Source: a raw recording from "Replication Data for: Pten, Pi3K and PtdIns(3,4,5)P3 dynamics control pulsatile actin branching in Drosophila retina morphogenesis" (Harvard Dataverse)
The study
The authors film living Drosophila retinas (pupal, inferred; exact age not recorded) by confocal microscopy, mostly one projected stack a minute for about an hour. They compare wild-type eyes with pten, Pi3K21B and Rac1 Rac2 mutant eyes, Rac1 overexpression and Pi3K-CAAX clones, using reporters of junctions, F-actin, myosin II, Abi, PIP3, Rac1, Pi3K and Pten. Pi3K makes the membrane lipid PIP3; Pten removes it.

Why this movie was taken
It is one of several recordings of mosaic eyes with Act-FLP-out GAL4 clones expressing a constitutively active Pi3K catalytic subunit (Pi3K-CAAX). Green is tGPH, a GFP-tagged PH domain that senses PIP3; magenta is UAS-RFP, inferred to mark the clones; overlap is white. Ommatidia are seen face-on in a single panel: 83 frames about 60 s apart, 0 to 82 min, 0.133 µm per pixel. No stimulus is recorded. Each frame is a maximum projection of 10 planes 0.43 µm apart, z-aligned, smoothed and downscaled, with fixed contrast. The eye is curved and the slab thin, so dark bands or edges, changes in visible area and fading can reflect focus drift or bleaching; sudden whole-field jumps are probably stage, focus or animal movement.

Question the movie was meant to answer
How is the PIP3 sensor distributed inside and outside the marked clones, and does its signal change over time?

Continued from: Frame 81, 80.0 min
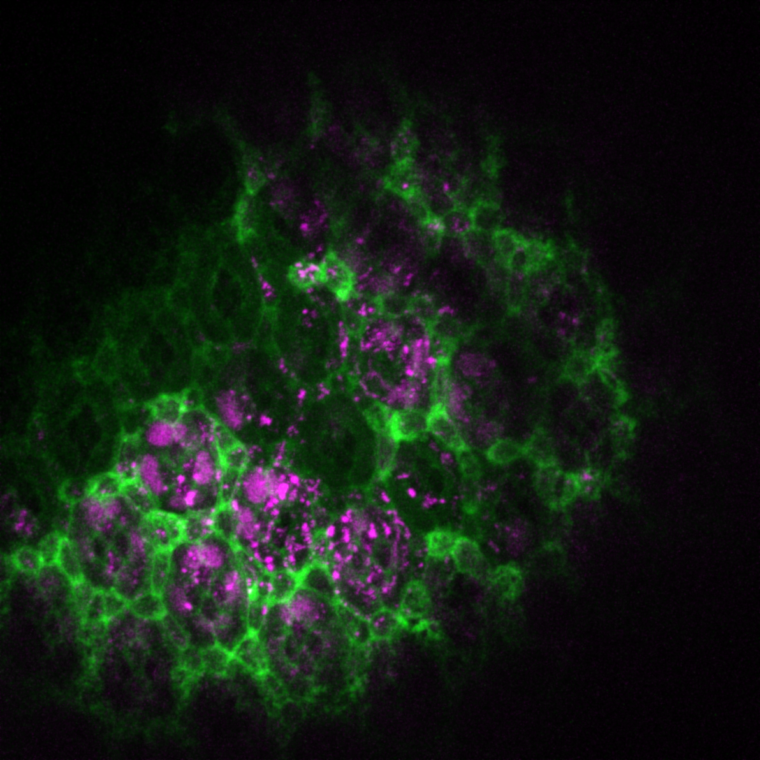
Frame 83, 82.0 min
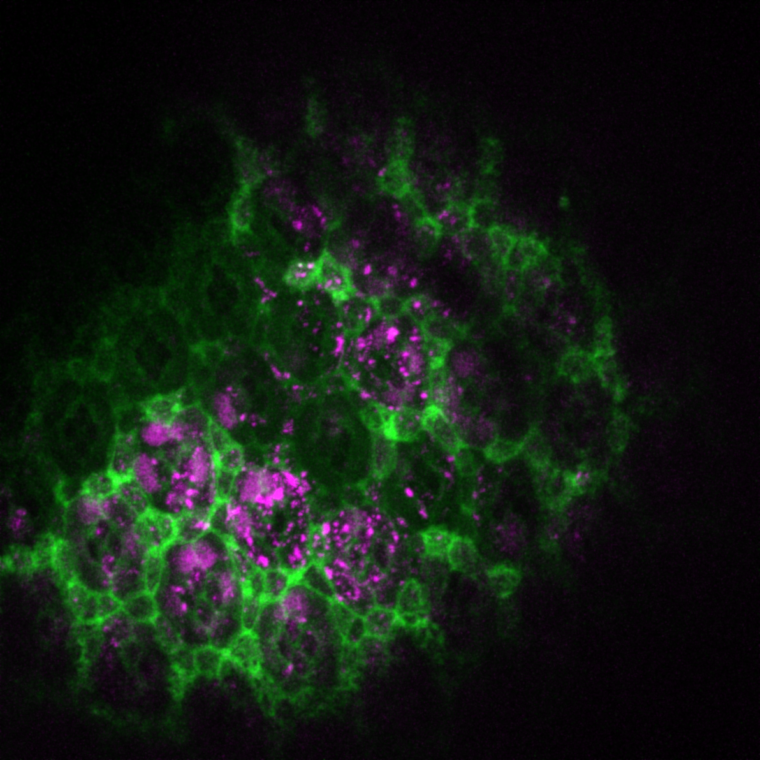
The clones end the recording with PIP3 still high at lattice cell membranes. tGPH remains strong in the central clone and faint in the unmarked honeycomb through the last two minutes. Over 82 minutes the central clone outlines have lost about a fifth of their signal and the nearby honeycomb about a third, so the contrast between them has not shrunk, and depth change or bleaching explains the loss better than falling clone PIP3. No clone-wide pulse or spread over the border appeared, which favours sustained Pi3K-CAAX synthesis exceeding Pten removal. Faster or local pulses remain possible, and the dimming margins cannot be used to judge PIP3 loss.

The rounded pair at the mosaic border becomes more angular again, the left cell flattening and keeping only a couple of bright RFP spots, while tGPH still marks both cells. This could be renewed contraction or a changed depth.

RFP vesicles redistribute faster than the cells change shape: in the puncta-rich clone ommatidium, the peripheral arcs of 80 min break into scattered dots by 81 min, and a small loop of puncta appears at its lower edge by 82 min. The surrounding sensor shows no matching change, so these compartments are probably not the main PIP3 pool.

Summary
Each retinal ommatidium has four cone cells and two primary pigment cells within a lattice of other pigment cells and bristle groups. Pi3K makes PIP3 at their membranes and Pten removes it. At 0 min, the clone lattice expressing constitutively active Pi3K already carries strong tGPH outlines, nearly three times the signal of the faint unmarked honeycomb. That difference lasts to 82 min without a visible clone-wide pulse or spread over the border, consistent with sustained synthesis exceeding removal. Meanwhile, single sensor-bright cells change outline. The isolated cell beside unmarked ommatidia fluctuates by about a fifth in area over the first 45 min, then from about 56 min is drawn into a thin crescent and dims. A wedge-shaped lattice cell extends a thin process for only about two minutes, at 13 to 14 min. Small RFP compartments, probably vesicles, regroup from minute to minute. The whole eye jumps by about 10 µm at 23 min. From early on, the visible disc shrinks, to about half by the end, and RFP bodies and then tGPH fade beyond the dark band, probably through focus drift, perhaps with bleaching.

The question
The movie answers the question partly. The distribution is clear in the 0, 19, 31 and 58 min frames: tGPH is strong around marked lattice cells, weaker inside marked ommatidia and faint across unmarked tissue. Isolated bright cells beside dim neighbours suggest a cell-autonomous effect. RFP and sensor do not match everywhere, because some border ommatidia with RFP puncta stay sensor-dim. Over time, central clone outlines lose about a fifth of their signal and the nearby honeycomb about a third, so the contrast persists to 82 min. Absolute stability is not established, because depth changes and fading confound intensity, beyond the dark band well before 40 min. Pulses that are local or faster than a minute remain possible, and brightness alone cannot separate PIP3 from sensor abundance.

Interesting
First, the isolated PIP3-high cell elongates and loses about a third of its peak tGPH between 58 and 69 min, while the unmarked honeycomb beside it barely dims. This is the one clear local fall in sensor, yet the cell may simply be leaving the slab. Nearby clone profiles open, close or lose a partner at the same time. Confidence is high for the changed appearance, low for contraction or PIP3 loss. Full-depth stacks with junction, myosin and membrane reporters, compared with wild-type lattice, would test this.

Second, marked ommatidial interiors show less sensor than the lattice, and some border ommatidia containing RFP puncta are nearly as dim as unmarked tissue (19 and 58 min). Cell types may differ in Pten activity, transgene level or membrane geometry, or the puncta may lie in thin neighbouring processes. The pattern is clear, its cause uncertain. Cell-type markers, Pi3K-CAAX staining and membrane-to-cytoplasm ratios would help.

Third, RFP puncta regroup into arcs, loops and scattered dots while the surrounding sensor shows no matching change (19–22 and 80–82 min). Similar puncta and streaks also rearrange each minute in a wild-type eye of this study carrying E-cadherin::Cherry, so such motion need not depend on Pi3K-CAAX. They may be endosomes or lysosomes carrying little PIP3. Confidence is high for redistribution, low for identity. Rab or lysosome markers with second-scale imaging, including RFP-only clones, would test this.

